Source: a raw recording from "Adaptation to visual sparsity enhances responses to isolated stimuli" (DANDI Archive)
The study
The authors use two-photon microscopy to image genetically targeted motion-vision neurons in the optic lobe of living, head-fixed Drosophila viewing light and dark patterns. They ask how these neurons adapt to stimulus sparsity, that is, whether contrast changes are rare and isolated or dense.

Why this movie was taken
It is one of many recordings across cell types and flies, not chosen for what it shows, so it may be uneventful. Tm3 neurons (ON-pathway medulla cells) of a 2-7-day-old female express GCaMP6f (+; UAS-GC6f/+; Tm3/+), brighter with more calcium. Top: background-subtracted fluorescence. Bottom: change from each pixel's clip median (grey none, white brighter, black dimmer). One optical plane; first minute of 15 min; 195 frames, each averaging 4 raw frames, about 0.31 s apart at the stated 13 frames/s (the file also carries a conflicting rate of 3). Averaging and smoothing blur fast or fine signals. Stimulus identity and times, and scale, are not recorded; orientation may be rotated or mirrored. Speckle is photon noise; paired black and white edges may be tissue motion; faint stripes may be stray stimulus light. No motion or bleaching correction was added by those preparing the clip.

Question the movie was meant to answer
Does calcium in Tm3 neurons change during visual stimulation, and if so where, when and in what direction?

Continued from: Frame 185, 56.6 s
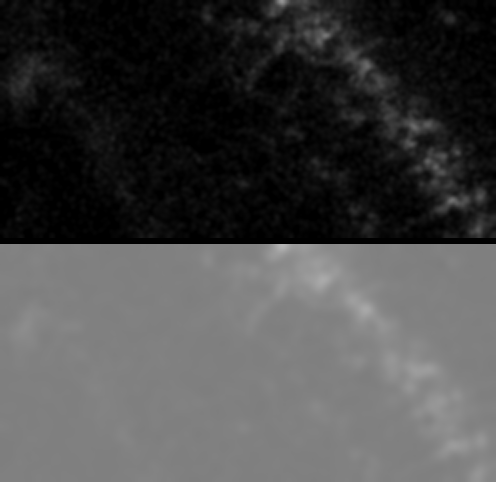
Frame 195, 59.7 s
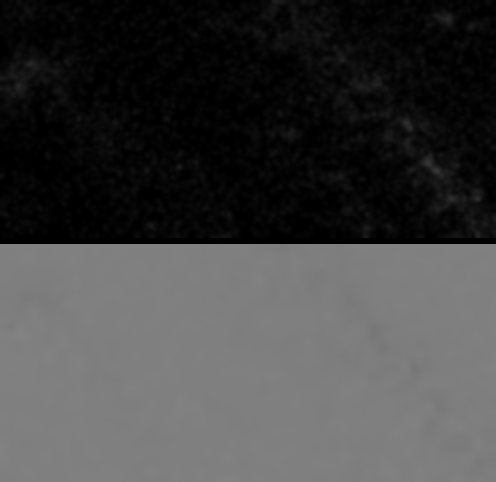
Tm3 neurons clear the last of their calcium load and return to rest, with no new transient to 59.7 s. The chain still holds a moderate load at 56.6 s, mainly at the near end. By 57.2 s it is near its median, with only a faint residue toward the near end, and from 57.5 s it lies at or slightly below it. ON drive has probably paused, and pumps and exchangers have restored resting calcium. The slight darkening is no larger than in earlier rests, so it does not show active inhibition.

This resembles the pause after 40.6 s, extending the likely repeat of the patterned sequence. The opposite band again clears last: its brightest cluster is still above rest at 57.5 s and settles by about 58.5 s, the same slow tail as after each earlier load.

Across this minute, Tm3 calcium rises repeatedly in the chain, the parallel row and the opposite band, first together, later in local sequences, and returns to rest by the end. The early shared rises coincide with field-wide stray light, so they are probably locked to flashes. The later sequences have no such marker, and without stimulus records adaptation remains unproven.

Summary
Tm3 neurons signal brightening in the medulla. Known from other work: when light rises, L1 releases less glutamate, so Tm3 is disinhibited, depolarises, admits calcium and drives targets including T4; GABAergic inhibition also shapes its ON response (PMC6845231). GCaMP6f reports that calcium here in a chain of varicosities, a parallel row joined to it by thin neurites, and a dimmer, diffuse opposite band. These are probably arbor layers of the same cells across neighbouring columns.

After resting at 0 s, the arbors ran seven shared transients, about 2 s apart, from about 4 to 17.5 s. Each came with raised photon noise across unlabelled tissue for about 1 s, the sign of stray light from a wide flash. In the chain each rose within one or two frames, began to fall while the light was still on, and cleared in about a second. The opposite band's brightest cluster cleared more slowly and stepped upward across the train. Flashes and rhythm stopped after about 17.3 s. Local, out-of-step activity followed at 25.2 to 27.4 s, then rest. A sequence at 36.9 to 40.6 s peaked at the far end before shifting to the near end. A transient at about 46 to 48 s began near-first and then jumped along the whole chain, and a similar far-to-near sequence came at 53.2 to 56.6 s. The chain was at rest by 57.5 s and stayed there to 59.7 s.

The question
Mostly answered. Calcium in Tm3 clearly changes, almost entirely as increases, in the chain, the parallel row, their connecting neurites and the opposite band. The 10.5 s frame shows the shared rise, 0.0 and 59.7 s show rest, 24.9 s shows weak, mainly near and middle activity, and 40.6 s shows a moderate load, largest at the near end. Darkening along the chain at rest is slight and probably reflects a median raised by activity, not inhibition. The seven early transients are probably locked to flashes, because the stray light rises with or just before them. The later sequences probably reflect patterned stimuli, but carry no such marker. Adaptation is unproven: across the flashes the far end's total load falls by over 40% by the fifth and the parallel row's peaks by about a third, while the near end holds steady, so local adaptation and a tilt in focus both remain possible.

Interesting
1. The order of activity among columns changes: shared up to 17.5 s, near-first around 26 s and at 46 s, and far-peak-then-near around 39 to 40 s and again at 55 to 56 s, 16 s later. A repeated pattern crossing their receptive fields could explain this. Confidence is moderate for the recurrence, low for motion direction. Mapping each column's receptive field and aligning traces to stimulus times would test it.

2. The opposite band follows the near end: it stays low when the far end peaks at 39.4 and 55.4 s and rises with or just after the near end at 26.5, 40.3 and 56.3 s. Its brightest cluster takes about 1 s to lose half its signal and up to 3 s to approach rest, against about half a second and one second in the chain. It is probably another arbor layer, or a larger Tm3 compartment, of the near-end columns. Confidence is moderate for calcium, low for its identity. A structural marker and volumetric imaging would decide.

3. The far end and parallel row lose response during the flash train, yet both peak strongly again at 47.4 s after rest, which argues against bleaching. Confidence is low that this is adaptation. Identical flashes before and after a pause, with a calcium-independent marker to monitor focus, would separate the two.

